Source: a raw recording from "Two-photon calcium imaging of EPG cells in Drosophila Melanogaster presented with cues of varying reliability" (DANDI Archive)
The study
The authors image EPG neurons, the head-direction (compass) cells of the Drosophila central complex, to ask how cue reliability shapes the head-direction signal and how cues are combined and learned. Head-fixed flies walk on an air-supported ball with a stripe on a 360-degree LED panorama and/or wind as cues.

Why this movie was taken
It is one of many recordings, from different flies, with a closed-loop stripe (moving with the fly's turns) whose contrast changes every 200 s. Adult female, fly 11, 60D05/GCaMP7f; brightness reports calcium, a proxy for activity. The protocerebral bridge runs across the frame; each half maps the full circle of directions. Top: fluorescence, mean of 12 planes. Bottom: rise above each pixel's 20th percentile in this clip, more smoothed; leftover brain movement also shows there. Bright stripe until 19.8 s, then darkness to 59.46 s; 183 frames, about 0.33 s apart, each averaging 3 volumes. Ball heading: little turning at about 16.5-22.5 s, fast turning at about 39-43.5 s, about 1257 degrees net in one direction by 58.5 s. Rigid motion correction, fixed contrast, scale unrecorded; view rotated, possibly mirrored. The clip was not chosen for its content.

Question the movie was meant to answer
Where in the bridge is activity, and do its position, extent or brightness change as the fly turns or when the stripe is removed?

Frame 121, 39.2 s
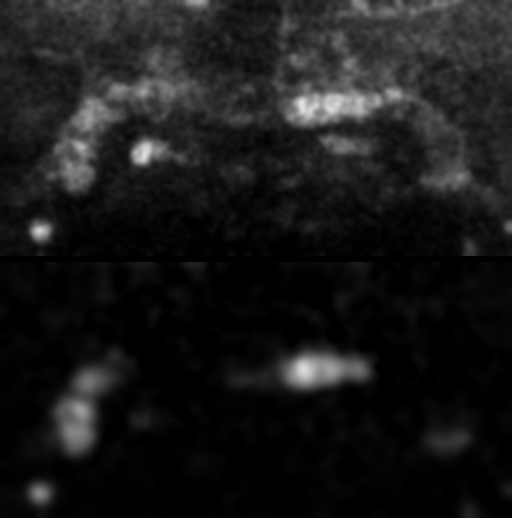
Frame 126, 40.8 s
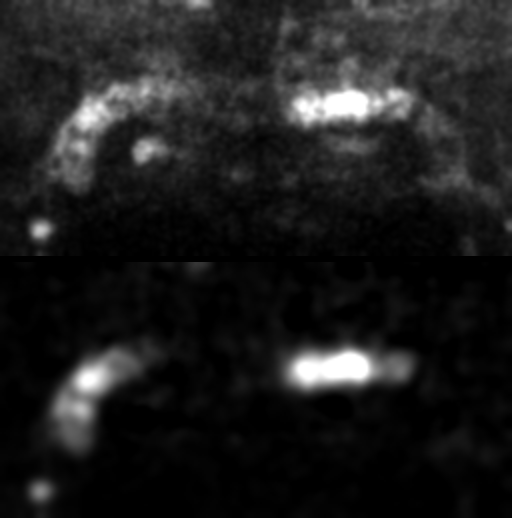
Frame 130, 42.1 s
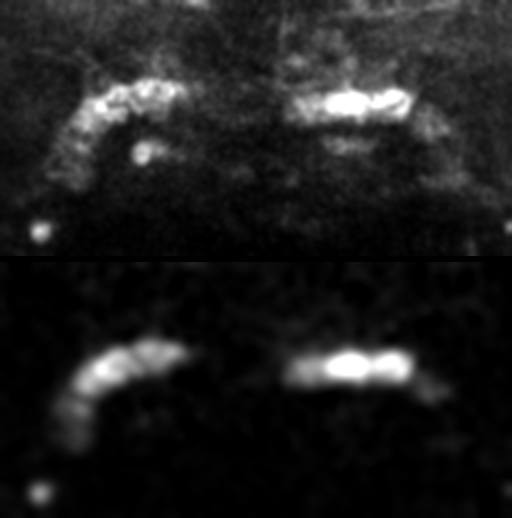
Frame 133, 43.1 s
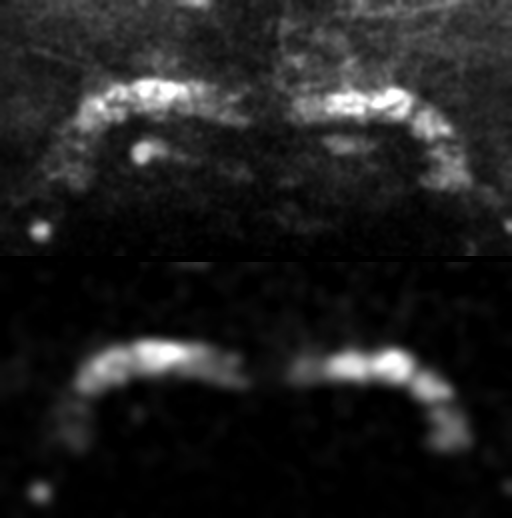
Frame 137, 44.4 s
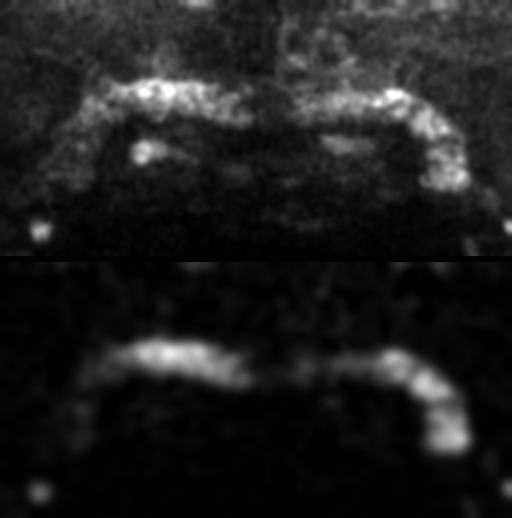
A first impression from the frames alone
In the dark the EPG compass reads fast turns at about a third of their size, and the resulting error persists. Seen: handovers between glomeruli carry the bump a little over 200° while the ball turns about 580° (39.0-44.4 s), and about 50° while it turns 158° (57-58.5 s). Both copies agree, and no step between frames exceeds about 50°. Up to 39 s bump and ball totals were nearly equal (about 375° each). Between the two fast turns the gap changes little, so slow turns are followed at a gain near one. Inference: the loss depends on speed, as expected if PEN velocity input saturates, and is not a uniformly low gain. A missed lap in the first turn is unlikely because the gap grew gradually, and it cannot explain the second shortfall of about 107°. The bump does not catch up later, so the stored heading itself is wrong.

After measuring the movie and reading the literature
Fly compass under-counts turns in the dark
In darkness, the activity bump that marks a walking fly's heading moved less than three-quarters as far as the ball in 16 of 17 large turn steps from four flies, but in none of the 3 large steps made with a stripe visible; whether turning speed is the cause is not shown.

What cannot be tested here comes first: the ball is given only every 1.5 s, each frame averages three volumes, fly 11 made no fast turn under the stripe, and nothing independent of the ball measures turning. Cause and mechanism are therefore inferred.

What is seen is that fly 11's compass bump moves much less than the ball during large turns in darkness. From 39 to 45 s the ball turned 595° and the bump 176-237° depending on the decode; from 57 to 58.5 s, 158° against 36-65°. The two bridge halves agree, and glomeruli brighten in order with no visible second pass. Across four flies, 16 of 17 dark bins of 80° or more had gain below 0.75, against 0 of 3 lit bins. The lit bins come from flies 10, 1 and 15; only fly 15 has both conditions. They show that the decoder can follow large turns but cannot validate the ball, which drives the stripe.

Three parts of the first interpretation fail or weaken. First, equal totals up to 39 s are not gain-one tracking: a dark reversal of 133° and a return of 144° were both under-read and cancelled. Second, speed dependence is not established. In fly 11, drift of about 10° per 1.5 s inflates slow following; the slow fit still over-predicts 5 of 5 fast bins, but fly 15 shows no difference, fly 14 the reverse, and the pooled difference is 0.20 (-0.14 to 0.55). Fly 11's slow gain was also low under the stripe (0.66). Third, the first gap is about 360°, so on the circle the bump kept its offset within about 20° until 57 s. Almost no error was stored, and the clip ends too soon after the second turn to test it.

Could processing have produced it? Plane averaging is unlikely to, since both halves agree. Calcium blur lowers the gain of single turns, and with frame averaging can erase exactly one lap when turning is saccadic; only 4 of 4,500 simulated runs resembled the observed graded loss, and turns of 106-158° cannot lose a lap. Choosing bins by ball size biases gain down if the ball is noisy. The 59 s excerpt limits any claim about persistence. A speed-dependent ball error remains possible.

The source reports low accuracy in darkness. The nearest paper opened, Turner-Evans 2017, regresses bump change on heading change and models saturation; Noorman 2024 notes variable gain; data cited by Vafidis 2022 show poor following of slow turns instead. What is left as new is only the dark-lit contrast for large turns, in few flies.

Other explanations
(a) PEN or ring-attractor velocity saturation, the first reader's inference. For: in fly 11 a line fitted to slow bins over-predicts 5 of 5 fast bins by 21-46°, and a published model predicts it. Against: absent in fly 15, reversed in fly 14; pooled difference includes zero. About 0.25 as a contributor.

(b) Uniformly low dark gain plus drift. For: fits fly 15 (0.41 slow, 0.45 fast); dark gain is already low at 30-100° (medians 0.53-0.58). Against: fly 11's fast bins are over-predicted. About 0.4.

(c) A full lap hidden by calcium blur and 3 Hz frames. For: the first gap is close to 360°, and simulated saccadic turning with 0.3-1 s decay lost the lap in 729, 1024 and 1253 of 1500 runs. Against: the loss is graded over three bins; only 4 of 4,500 runs matched all four bins within 35°, all at 1 s decay, and the two best needed steps of 93-133° against about 50° seen. It does not explain the turns of 106-158°. About 0.08.

(d) The ball reading over-counts fast turns, or the ball moves more than the fly intends. A single unwrapping slip does not give a loss graded over 4.5 s, but a speed-dependent ball error cannot be excluded with these data. About 0.2.

(e) Decoder or brain-motion artefact. Two halves, several decodes and the lit turns argue against it. About 0.03.

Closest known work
Nearest opened: PMC5440168 (Turner-Evans 2017, opened by keyword). Same: EPG bump in flies walking in darkness, with change in bump against change in heading per turn and fitted slopes (Fig. 11 supplement 1). Its model predicts EPG bump velocity saturating at high rotational speed (Fig. 10E), and its measured PEN tuning is sigmoidal with a bandwidth of 145±82°/s. Differs: saturation of the bump is modelled, and no light/dark comparison of fast turns was found in the passages read. Left as new: only the dark-versus-lit contrast for large turns in these clips.

PMC11537979 (Noorman 2024, opened by keyword). Same: flies in darkness, regression of bump velocity on fly velocity, and it states that the gain of angular integration varies between flies, as previously observed. Differs: it reports no apparent failure to track small velocities and no apparent nonlinear integration across bump orientations, and it removes gain rather than studying it.

PMC9286743 (Vafidis 2022, opened by keyword). Model. It reports that flies integrate poorly in darkness (bump-heading correlation 0.3-0.95) and that measured fly gain curves (Seelig & Jayaraman 2015, Extended Data Fig. 7G,J) are flat at SMALL speeds, the opposite of slow turns being followed best. It also describes saturation of rotation cells at high speed.

PMC4704792 (which I took to be Seelig & Jayaraman 2015) is not in the open collection. Its gain plots are the most direct earlier data, known here only through the paper above.

PMC12321575 (source) opened by keyword: low accuracy in darkness only.

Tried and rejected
Raw-intensity decode of the right half gave a 119° step; normalising each glomerulus reduced it to 77° or 61°.

The top-panel decode failed (it returned NaN from my script). The bottom panel was used throughout.

The first simulation script crashed on an index error and was rerun.

Fly 5 after 45 s was excluded from the gain tables, because its signal is weak and the decodes diverge.

Lag scan: the best match of bump to ball is at 0 to +0.25 s, so a long delay does not explain the shortfall.

Persistence of the heading error: rejected for the first turn, because the gap is about 360° and closes on the circle.

"Gain near one for slow turns": rejected as stated, because it mixes drift with following.

Not run: a turn-by-turn test with longer windows to separate calcium lag from true loss; the ball is supplied only every 1.5 s.

